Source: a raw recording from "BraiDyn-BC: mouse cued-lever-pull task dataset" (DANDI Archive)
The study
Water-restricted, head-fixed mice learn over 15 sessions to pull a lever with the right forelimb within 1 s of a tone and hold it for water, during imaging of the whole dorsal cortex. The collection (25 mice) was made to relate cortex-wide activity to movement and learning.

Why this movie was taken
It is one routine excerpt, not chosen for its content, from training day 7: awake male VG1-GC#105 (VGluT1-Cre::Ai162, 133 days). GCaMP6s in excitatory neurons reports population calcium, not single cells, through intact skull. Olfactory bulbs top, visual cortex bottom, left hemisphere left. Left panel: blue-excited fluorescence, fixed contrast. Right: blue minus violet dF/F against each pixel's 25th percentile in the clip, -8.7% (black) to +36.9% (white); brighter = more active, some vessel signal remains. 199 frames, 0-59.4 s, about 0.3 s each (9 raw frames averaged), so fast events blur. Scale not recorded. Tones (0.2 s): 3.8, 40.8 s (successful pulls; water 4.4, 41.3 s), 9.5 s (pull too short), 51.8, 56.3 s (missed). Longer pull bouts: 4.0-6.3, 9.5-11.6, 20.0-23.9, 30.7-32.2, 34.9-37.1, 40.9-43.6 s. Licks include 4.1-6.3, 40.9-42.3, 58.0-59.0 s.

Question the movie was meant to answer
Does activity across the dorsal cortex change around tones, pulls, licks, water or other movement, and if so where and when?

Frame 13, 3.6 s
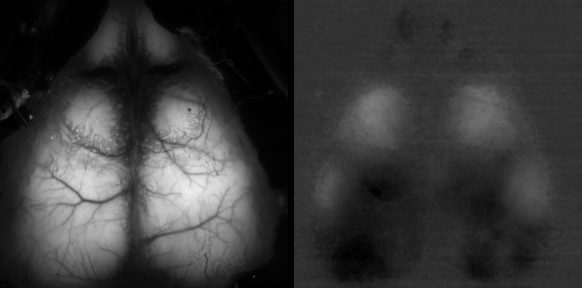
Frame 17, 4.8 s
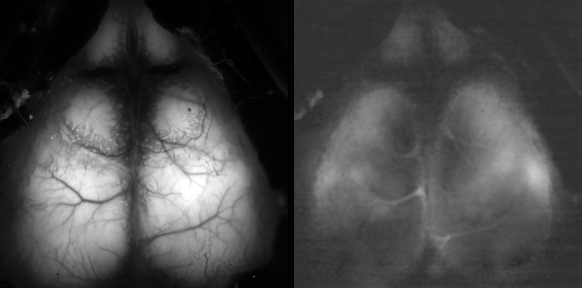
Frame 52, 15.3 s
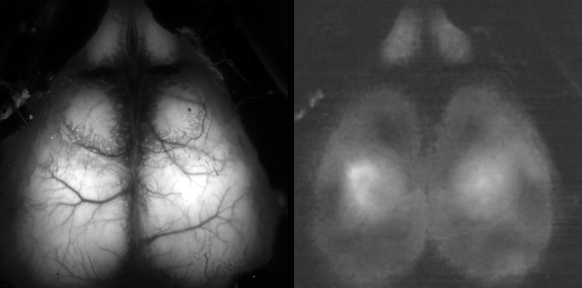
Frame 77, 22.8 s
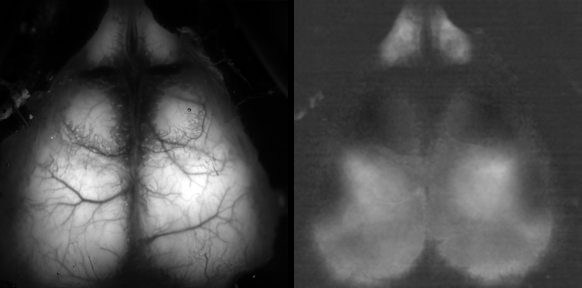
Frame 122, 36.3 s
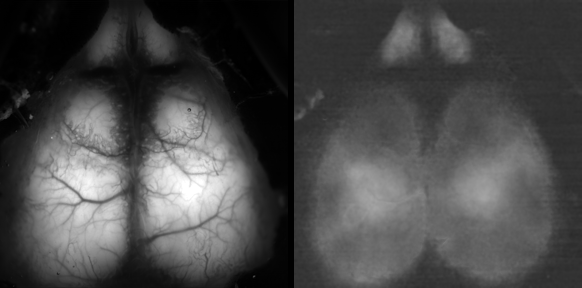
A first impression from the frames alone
The cortical pattern already present at tone time separates answered from missed tones. Seen, with my notes: before all three tones that were followed by a pull (3.8, 9.5, 40.8 s), frontal-motor neurons were active. At 3.6 and 40.5 s posterior cortex was at or below baseline and the bulbs were not active. Before both missed tones (51.8, 56.3 s), lateral somatosensory or posterolateral cortex was strongly active and the bulbs were high. Inference: tone use may depend on a frontal-led, posterior-quiet, low-sniffing state, and sensory-dominated states may leave the mouse unready. Another reading is that the mouse was already launching self-paced pulls that happened to meet the tone. Five trials are far too few, and the two missed tones are adjacent, so satiety or slow drift could explain the split.

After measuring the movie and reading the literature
Pre-tone brain pattern tracks pulling, not tone use
In one minute from one mouse, the side and back of the cortex and the smell centres were quiet before the three tones it answered and active before the two it ignored, but both ignored tones fell in one late spell without pulling, random moments chosen the same way usually show the same split, and it did not repeat in the two other movies that could test it.

Three checks could not be made: whether the mouse would have pulled without the tone, what its face was doing, and whether the pattern holds over whole sessions. The claim is therefore about one minute of one mouse.

What is seen is robust. In 5 of 5 tones, olfactory bulb, lateral somatosensory and visual cortex were lower before the three answered tones than before the two missed ones (lateral somatosensory -4.5 to +0.9% against 21%). This survives every shift of region, window, lag and detrending tried (162 of 162) and appears in each hemisphere and in raw blue fluorescence. Frontal activity, the first reader's leading feature, separates the outcomes in none of the 162 variants.

What it means is weaker. Both misses fall in one pull-free epoch after 48 s, when lateral somatosensory cortex and bulb stay high throughout. Drawing three random no-pull moments before 48 s and two after gives the same perfect split in 84% of draws for the frontal-minus-lateral balance, 88% for lateral somatosensory cortex and 78% for the bulb. The excerpt alone can thus produce the link with outcome.

The same state preceded 5 of 7 uncued pulls, so it is not specific to tone use. Tone-to-pull intervals were 0.2, 0.0 and 0.1 s; the 0.0 s pull cannot be a reaction, while 0.2 s could be. That the mouse was self-timing its pulls is my inference.

Several results go against a pure epoch account. Visual quiet before the tones is not explained by it (30% of draws). Ready episodes led to a pull 7 of 7 times here, against a 58% base rate before 48 s, though the criterion was set after seeing the data. Yet before 48 s the balance does not predict uncued pulls moment by moment (AUC 0.66, p 0.31), and for all pulls time since the last pull does better (0.78 against 0.70).

It does not generalise. Ready episodes led to pulls in 3/4, 3/4, 2/5, 0/7 and 1/9 cases in the five other movies, none above chance. In the same mouse on day 12, tones at 18.8, 40.6 and 45.4 s were missed in that state. In the two movies with both outcomes, separation was at chance, with only eight tones.

The source text shows pull-aligned activity and bulb signals that follow the pupil, but no pre-tone comparison by outcome. The nearest known result is PMC7758730: before misses, which come in runs, mouse cortex is in a different state, strongest in somatomotor cortex and tied to engagement. PMC9671502 shows structured activity for seconds before self-initiated pulls. Only the bulb and the frontal balance would be new, and neither repeated.

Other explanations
1. A frontal-led, posterior-quiet, low-sniffing state is needed to use the tone (first reader). For: 5 of 5 tones split; ready episodes 7 of 7 in this clip; visual quiet. Against: frontal separates in 0 of 162 variants; the pattern precedes 5 of 7 uncued pulls; same mouse, day 12: 0 of 7 ready episodes led to a pull and at least 3 of 11 tones (18.8, 40.6, 45.4 s) were missed in that state; 1062 answered its 18.0 s tone with latSS at its 96th percentile. About 10%.

2. A marker of being poised to pull, cued or not, beyond time since pull and epoch. For: 7 of 7 above. Against: in the other movies 3/4, 3/4, 2/5, 0/7, 1/9 ready episodes led to a pull, none above chance (p 0.20, 0.41, 0.68, 1.0, 0.89); the pattern (cut at 2%) preceded 1 of 6, 1 of 8, 1 of 10, 0 of 4, 2 of 6 uncued pulls there. About 12%.

3. Uninstructed movement (whisking, sniffing, grooming) fills the late epoch. For: bilateral latSS with high bulb. Against: load sensor 0.4 in 50-52 s and 0.6 in 54-56 s; it is blind to whiskers. May be the content of the state, not an alternative. Untested.

4. Blood flow, baseline or processing artefact. Against: raw blue shows it and detrending leaves it. Violet was not available alone. About 3%.

5. Chance with, in effect, one missed epoch: cannot be excluded for the link with outcome; about 10%.

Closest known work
Nearest: PMC7758730 (Curr Biol 2020; opened, passages). Widefield imaging before stimuli, Choice against Miss: misses come in sequences; the pre-stimulus difference is global, strongest in somatomotor (stereotaxically barrel) cortex and tied to engagement more than accuracy; mean baseline fluorescence slightly lower before Choice. Same: lower baseline before answered trials, lateral somatosensory, misses in a run. Differs: its main measure is 3-6 Hz power, not measurable at 0.3 s per frame; wheel task; no bulb or frontal balance in the passages read. Left as new: only the bulb and the frontal-minus-latSS balance, and neither repeated.

PMC9671502 (eLife 2022; opened, passages): self-initiated lever pulls preceded by seconds of structured cortical activity; repeated pulling itself creates slow oscillations. Same: self-timed pulls and that confound. Differs: no tones; motor cortex inhibited before pulls.

PMC8186564 (Neuron 2021; opened, passages): temporal expectation modulates motor cortex recruitment; widespread action activity absent on misses. Differs: after stimulus onset, visual task.

PMC11016285 (Cell Rep 2024; abstract only): arousal and uninstructed movements predict performance states.

PMC12307678 (source; opened): pull-aligned activity, no pre-tone outcome analysis.

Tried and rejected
- Frontal as predictor: 0 of 162 variants.
- Pooling 27 tones in five task movies: bulb AUC 0.24 (p 0.02), frontal minus latSS 0.78 (p 0.02), medial somatosensory 0.18 (p 0.01); without the main clip 0.32 (p 0.21), 0.69 (p 0.18), 0.27 (p 0.08). Direction is kept but not significant; pooling confuses mouse and session with outcome.
- Main plus day 12, same mouse, 3 answered and 13 missed tones: visual cortex AUC 0.00 (p below 0.01), medial somatosensory 0.03 (p 0.01), frontal minus latSS 0.90 (p 0.03). This goes against my reading, but all answered tones come from one session.
- Pull prediction within 1 s elsewhere: smallest circular-shift p is 0.07; frontal minus latSS is in the same direction in 823 and 862 (0.65, 0.64), reversed in 1062, 670, 673.
- "Every moment 3 s or more after a pull was followed by a pull within 1 s" before 48 s (2.55 s in all, partly cued): dropped as evidence, since no gap there exceeded 4 s; 52%, 78%, 14%, 9%, 11% elsewhere.
- Low bulb as a requirement: 862's 3.9 s answered tone had bulb +4.8%.
- Averaging, projection, excerpt: 0.3 s bins cannot create a 20% difference seen in frames wholly before the tone and at lags of 1-2 frames, but hide fast events. The percentile baseline only shifts each pixel. The one-minute excerpt CAN produce the link with outcome: it holds one missed epoch.
- Regions placed by eye; 1062's bulb is partly out of view. First load failed on a missing module.

